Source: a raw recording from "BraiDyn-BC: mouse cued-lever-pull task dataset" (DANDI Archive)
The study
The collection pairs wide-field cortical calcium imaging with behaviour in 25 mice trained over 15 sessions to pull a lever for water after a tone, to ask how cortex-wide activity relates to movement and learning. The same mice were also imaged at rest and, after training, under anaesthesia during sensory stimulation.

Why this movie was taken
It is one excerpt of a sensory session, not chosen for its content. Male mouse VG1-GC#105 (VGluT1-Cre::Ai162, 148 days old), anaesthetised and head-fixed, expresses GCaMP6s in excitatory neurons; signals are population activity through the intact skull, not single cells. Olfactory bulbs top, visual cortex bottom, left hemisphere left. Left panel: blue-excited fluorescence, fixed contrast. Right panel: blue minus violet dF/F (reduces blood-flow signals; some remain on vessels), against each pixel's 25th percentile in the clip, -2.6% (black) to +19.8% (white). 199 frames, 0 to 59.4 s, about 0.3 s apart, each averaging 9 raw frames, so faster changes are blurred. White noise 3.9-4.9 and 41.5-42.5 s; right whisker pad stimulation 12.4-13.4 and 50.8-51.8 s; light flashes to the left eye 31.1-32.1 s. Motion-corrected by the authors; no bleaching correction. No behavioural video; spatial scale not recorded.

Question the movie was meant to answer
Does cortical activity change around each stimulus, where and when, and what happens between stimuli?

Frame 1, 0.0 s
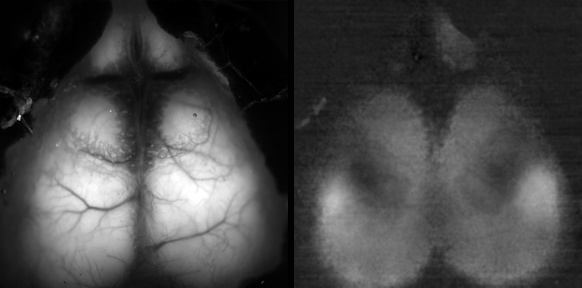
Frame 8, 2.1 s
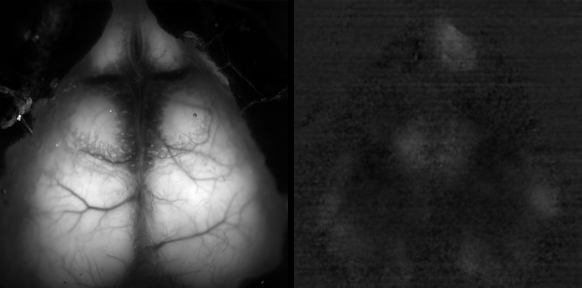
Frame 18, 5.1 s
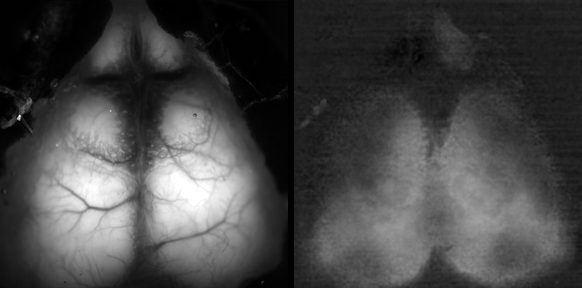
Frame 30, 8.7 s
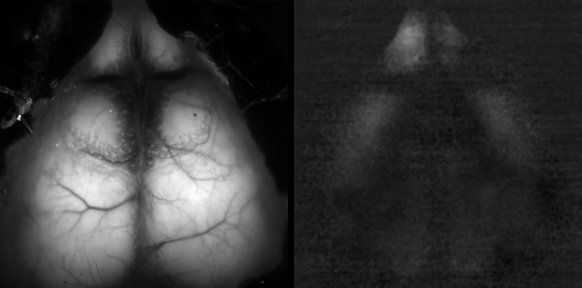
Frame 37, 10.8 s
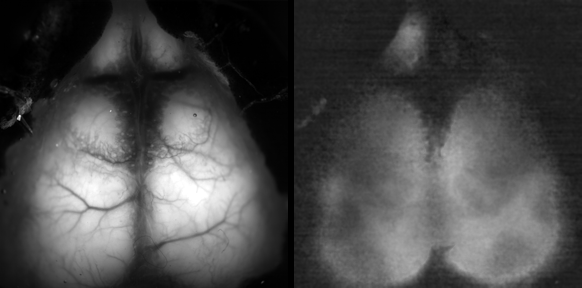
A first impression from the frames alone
The two olfactory bulbs swap dominance over tens of seconds, independently of the cortex. Seen: the right bulb is higher at 0-5 s and the left at 6.6-15 s. They are about equal at 16.8-18 s, then the right is higher at 20-26 s and the left at about 28-40 s. The left is below baseline at 45.6-49.8 s, and the right is dark at 51.6-59.4 s. Neither bulb follows the bilateral cortical up and down states. Known: each bulb is driven mainly by its own nostril, and bulb neurons follow breathing. Inference: uneven or alternating nasal airflow, or one-sided modulation of the bulbs, could drive the split. The notes say the bulbs rise and fall together in other clips, including this mouse awake, so the split may be tied to state. Residual blood flow remains possible.

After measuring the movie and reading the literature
Two smell centres drift separately in one mouse
In one 60-second clip of one anaesthetised mouse (1 of 6 clips examined), slow activity in the left and right olfactory bulbs rose and fell independently while faster ripples stayed in step; in the other five clips, including two of the same mouse awake, the bulbs moved together, and the cause is unknown.

The cause of this event could not be tested: breathing, nostril airflow, true violet frames and the rest of the session are missing. What follows describes one minute of one mouse, 1 of 6 clips.

Each olfactory bulb listens mainly to its own nostril (established), yet the bulbs usually act together here. In this anaesthetised mouse they did not. The left bulb swelled twice, to about 9% at 13 and 34 s; the right rose once, to about 4% at 20 s, and later sank below baseline. Their correlation was -0.02, and neither followed the cortex. The first reader's time windows are right, but "swap" overstates it: the bulbs are independent rather than opposed.

The change looks like calcium activity. It is present in blue intensity with no violet subtraction or pixel baseline (r 0.07; -0.08 and 0.19 in the two halves). Motion is negligible and whole bulbs move as units. Violet can only be inferred; its left-right swing is about a tenth of the signal even allowing for unknown display damping. Frame averaging and the fixed baseline cannot readily make it, but the excerpt may be unrepresentative.

The same measurement finds tight coupling in 5 of 5 other clips: 0.91 and 0.87 in two anaesthetised mice, 0.93 and 0.94 in this mouse awake, 0.98 in another awake mouse. Anaesthesia alone is therefore not enough. The anaesthetised controls come from later in their sessions, so mouse and timing are confounded.

The split is confined to slow change: -0.04 below 0.1 Hz, 0.82 above 0.3 Hz. Fast coupling occurs in 6 of 6 clips. The fast part is specific to the bulbs and may be breathing, untested.

Does the ripple reveal the source? At 0.6-1.0 Hz its left-right ratio follows the slow split (r 0.60, p 0.011), as unequal nasal input predicts, but this is one of eight uncorrected tests and falls to p 0.10 after violet subtraction. At 1.25-1.5 Hz there is no reliable relation. I had leaned to central modulation on that band and withdraw it. I now favour unequal nasal input weakly (45%) over one-sided excitability (30%).

The nearest work I opened reports slow oscillation, over several minutes, in a few anaesthetised rat bulb neurons, mostly unaltered by nerve block, without comparing sides. A wide-field study placed seeds in both bulbs, so unreported examples may exist. I found no left-right comparison in the source passages read. What is left as new is a clear, unrepeated example of slow independence with fast coupling.

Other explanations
1. One-sided central or intrinsic change of bulb excitability, about 30%. For: fast coupling persists while slow levels separate; a few rat bulb units oscillate over several minutes, mostly unaltered by olfactory-nerve block. Against: sidedness never shown there, periods longer; the 0.6-1.0 Hz result favours nasal input. I tested whether the 1.25-1.5 Hz ripple argues against airflow: it does not. Blue r -0.30 (p 0.39) reverses to +0.20 (p 0.50) in the corrected signal, and a larger right ripple is also present in the five coupled movies.
2. Residual blood flow, motion, bleaching or display, about 12%. For: violet only inferred, damping unknown. Against: blue alone, small inferred violet, shift, rises and falls in both directions.
3. Stimulus-evoked, about 5%. Left swells start near 5, 27 and 50 s; noise was at 3.9 s, flash at 31.1 s and whisker at 50.8 s: no consistent pairing. L-R relates weakly to visual cortex (about 0.5 on the map after cortex regression), probably because the flash falls in the second swell; not tested further.
4. Other or chance, about 8%. r near zero between two slow signals is not significant in itself (phase-randomised 95% bound 0.51), and best lagged r 0.78 at 15 s rests on about two cycles. A delayed shared drive cannot be excluded. What stands out is the loss of coupling present in the other 5 of 5 clips.
5. Classical nasal cycle: included under nasal input but unlikely by timescale (human dominance about 2 h).

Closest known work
Nearest: PMC3166066 (opened): anaesthetised rat bulb units, a few oscillating over several minutes, mostly unaltered by olfactory-nerve block. Same: slow spontaneous bulb change under anaesthesia. Left as new: simultaneous whole-bulb view showing the two sides slow-independent while fast-coupled, in one clip.
PMC5648115 (opened, passages): wide-field GCaMP6 in ketamine/xylazine and awake mice, infraslow band, seeds in both bulbs. No bulb decoupling in the passages read; its figures may hold relevant data.
PMC3610170 (opened, passages): breath-locked bulb fluorescence, 0.79 Hz under anaesthesia; no left-right slow split.
PMC5053491 (opened, passages): human nasal cycle, about 2 h; intervals under 15 min treated as noise.
PMC7244196 (opened, passages): infra-slow accessory-bulb activity; different structure, no left-right comparison.
PMC3778317 (opened, introduction; abstract): basal forebrain stimulation changes bulb firing for 2-35 s; evoked.
PMC8422849 (opened, passages): dual bulbs in odour coding; no spontaneous split.

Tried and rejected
My earlier lean to central modulation, based on the 1.25-1.5 Hz ripple: withdrawn, not significant, sign unstable between channels.
Strict alternation: about two cycles only.
Motion, cortical bleed-through, local spot or vessel: rejected.
Slow linear drift: detrended blue r -0.10.
Fast part as whole-frame noise: it is specific to the bulbs on the map, left-right r 0.83 after violet subtraction, 0.09 with corrected frontal cortex, 0.07 with motion; part of it (0.17-0.18% of 0.38-0.44%) is removed by violet subtraction, so it is not purely calcium.
Averaging: 0.3 s boxes pass only 0.1-11% of a 3.0-3.4 Hz rhythm, so breathing near the 3.33 Hz frame rate is a poor source of slow swings of up to 9%; ripple frequencies may be aliases. The 25th-percentile baseline is constant in time and cannot create the split. The excerpt can exaggerate it: one minute of 15 may be unrepresentative.
Ten searches gave no direct match.

